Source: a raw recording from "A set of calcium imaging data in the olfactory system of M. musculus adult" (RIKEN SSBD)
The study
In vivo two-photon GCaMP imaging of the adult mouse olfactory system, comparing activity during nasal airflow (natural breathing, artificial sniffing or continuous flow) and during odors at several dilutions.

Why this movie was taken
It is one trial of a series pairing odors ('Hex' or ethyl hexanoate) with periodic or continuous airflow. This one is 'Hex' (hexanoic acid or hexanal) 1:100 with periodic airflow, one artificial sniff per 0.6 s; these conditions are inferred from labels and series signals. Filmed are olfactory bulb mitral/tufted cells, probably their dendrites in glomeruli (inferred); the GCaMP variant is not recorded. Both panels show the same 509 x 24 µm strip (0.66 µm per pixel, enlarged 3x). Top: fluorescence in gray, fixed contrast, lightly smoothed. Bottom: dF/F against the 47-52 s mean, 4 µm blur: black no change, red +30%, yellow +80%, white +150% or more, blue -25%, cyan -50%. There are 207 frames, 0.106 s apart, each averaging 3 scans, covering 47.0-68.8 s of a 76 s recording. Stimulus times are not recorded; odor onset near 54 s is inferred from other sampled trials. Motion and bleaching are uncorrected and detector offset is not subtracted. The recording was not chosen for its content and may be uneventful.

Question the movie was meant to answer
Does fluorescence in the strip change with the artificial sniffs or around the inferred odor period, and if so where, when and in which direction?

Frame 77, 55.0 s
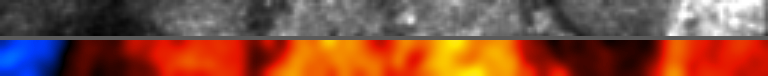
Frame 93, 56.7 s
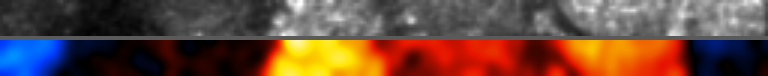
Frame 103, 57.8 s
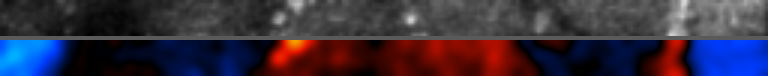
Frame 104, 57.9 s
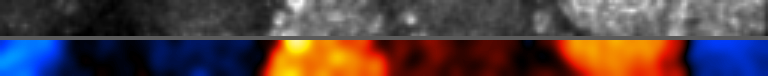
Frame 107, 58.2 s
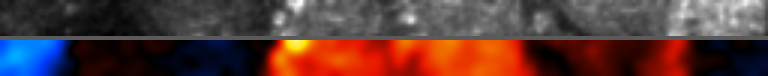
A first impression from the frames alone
Suppression starts within the first odor sniff and lifts over several seconds, peaks before troughs. Seen: the dimmer end misses its first rebound at 55.0 s, sits 24-35% low with almost no rhythm, then regains its sniff peaks stepwise from 61.6 s. Those peaks go from about 19% low to 14% low, to near the mean, to 15% high by 66.4 s, while troughs stay near 28% low for much longer. Inference: the rhythm is gated and then regained in size from a fixed floor, rather than the whole signal being shifted. That suits lost rhythmic input, for example odor blocking or inversely activating the receptors that respond to airflow, with slow unbinding. Shunting inhibition that decays over seconds is an alternative. Fast onset with slow recovery is not explained by the background.

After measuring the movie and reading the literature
Odor silences a glomerulus's sniff rhythm; peaks return first
When odor arrives, one spot in the olfactory bulb that lights up with every puff of clean air goes nearly silent within that sniff, and after the odor ends its beat comes back over about five seconds, with the size of the beat recovering about a second before the average brightness.

A glomerulus-like region at the left edge of the strip brightens with every artificial sniff of clean air. When odor arrives it misses its next beat and stays dark and nearly flat until the odor ends. Its rhythm falls to 12% of normal while the right end keeps beating. Silencing and slow return appear in 6 of 6 movies, with periodic or continuous air and both odors, but all seem to show the same region of one animal.

What could not be tested comes first. Nobody imaged the sensory axons, blocked inhibition or measured odor in the nose here, so the cause is inferred.

The fall is no faster than the ordinary fall after each sniff and ends near a common floor. Losing the drive would be enough.

After odor, peaks climb over eight or nine sniffs from 47% below baseline to 29% above; troughs climb from 62% below to their usual 31% below. The first reader's fixed troughs at -28% are wrong: that is close to the normal trough, and the troughs rise with a lag. The lag is real. The rhythm reaches half its size 1.16 s before the mean in both Hex movies and 0.53 s before it with ethyl hexanoate, where half-recovery alone is borderline. Frame averaging and smoothing do not create it: a simulated proportional return, given the same analysis and the recording's own noise, falls short, and other gammas and windows keep it.

So the return is neither a plain shift nor, for Hex, a plain rescaling. A fading subtraction with a threshold fits best in 2 of 3 periodic movies: the tips of the waves emerge first. In the third a simple shift fits best, and autocorrelated frames overstate these differences.

I favour lost sensory input, moderately. Suppression ends sooner with ethyl hexanoate in 3 of 3 movies than with Hex in 3 of 3, although ethyl hexanoate excites the strip more. Against this, under continuous air the odor exciting the strip more also suppresses more completely, as lateral inhibition predicts; under periodic air the order reverses. Slow odor clearance could also set the timing.

The nearest paper opened, PMC8059884, shows suppressed mitral/tufted calcium rarely coincides with excited glutamate input, while leaving room for inhibition between glomeruli. What I did not find there is the sniff-by-sniff order of recovery. The probable source paper and its laboratory's sensory-neuron study could not be opened. This is a clean new case of a known kind; axon calcium imaged here would locate the loss.

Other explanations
1. Lateral or feedforward inhibition in the bulb, decaying over seconds (about 35%). For: fading subtraction gives the threshold-like return; neighbours are strongly excited; in 3 continuous movies depth rises with strip excitation. Against: in 3 periodic movies depth does not, and Ehx suppression ends sooner in 3 of 3 despite greater excitation; starts within about 0.2 s of the neighbours' rise, which is suggestive only. The inhibiting glomeruli may lie outside the strip.
2. Proportional (divisive, shunting) gain loss from a fixed floor, the first reader's reading. Fits better than a shift in 2 of 3 periodic movies but worse than a threshold in 3 of 3; fails the lead simulation in Hex_7 and Hex_8, borderline in Ehx_4.
3. Odor clearing slowly from nose or tubing sets the time course under any mechanism. Not excluded. Against one common clearance: other columns switch off sharply at about 60.7 s and columns 190-218 resume abruptly near 62.3 s in the same movie.
4. Scattered neighbour light or interneurons making the small residual rhythm during odor. Possible; minor.
5. Motion, bleaching, airflow failure, display scaling: do not explain it.

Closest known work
Nearest opened: PMC8059884, dual glutamate and calcium imaging of mitral/tufted cells. Same: odor suppresses glomerular mitral/tufted calcium; abstract says this is nearly always accompanied by suppressed glutamate; suppressed calcium rarely occurs with excited glutamate (2 of 72 anesthetized, 5 of 92 awake). That study also found suppressive calcium components more often than glutamate ones in anesthetized mice (1.8% v 0.7% of pairs), and allows interglomerular inhibition in a small fraction, which speaks for rival 1. What is left as new, in passages read: the sniff-by-sniff return of a clean-air rhythm after odor, rhythm ahead of mean.
PMC7335155 (opened): odor antagonism and some inhibitory responses in sensory neurons; mixtures, no rhythm recovery.
PMC13116878 (opened): airflow-evoked basal glomerular activity; no odor-gating analysis in passages read.
PMC7378796 (opened): sniff-locking of sensory and mitral/tufted signals; no such recovery in passages read.
PMC6397952 (opened): concentration-change coding; different.
PMC6367436 (search result only): sparse lateral inhibition.
PMC7443284 (Xu 2020): tried, not in the open collection. Inagaki 2020 (sensory-neuron inhibition, same laboratory), Pfister 2020 and Economo 2016: known only from citations, not opened.

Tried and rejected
Proportional return: rejected by the lead simulation in 2 of 3 periodic movies, borderline in the third. Unrectified shift: worst model for 2 of 3, best for Ehx_4. Separate tonic and phasic time constants: better than gain, worse than threshold in both Hex movies; worst in Ehx_4. Active suppression faster than decay at onset: not seen. Suppression depth following total strip excitation: yes in continuous, no in periodic movies. Phase: left rhythm 7-24 ms early in the first recovering cycles, a fraction of a frame, not built on. Lead at 70% in Hex_8 (2.0 s) reflects noisy amplitude. No other region recovers from a comparable suppression within the window, so the lead has no second region as a check. A check failed on syntax and was rerun as a check. My first report said Ehx suppresses less in general; a check shows this holds only with periodic air, so it was narrowed.

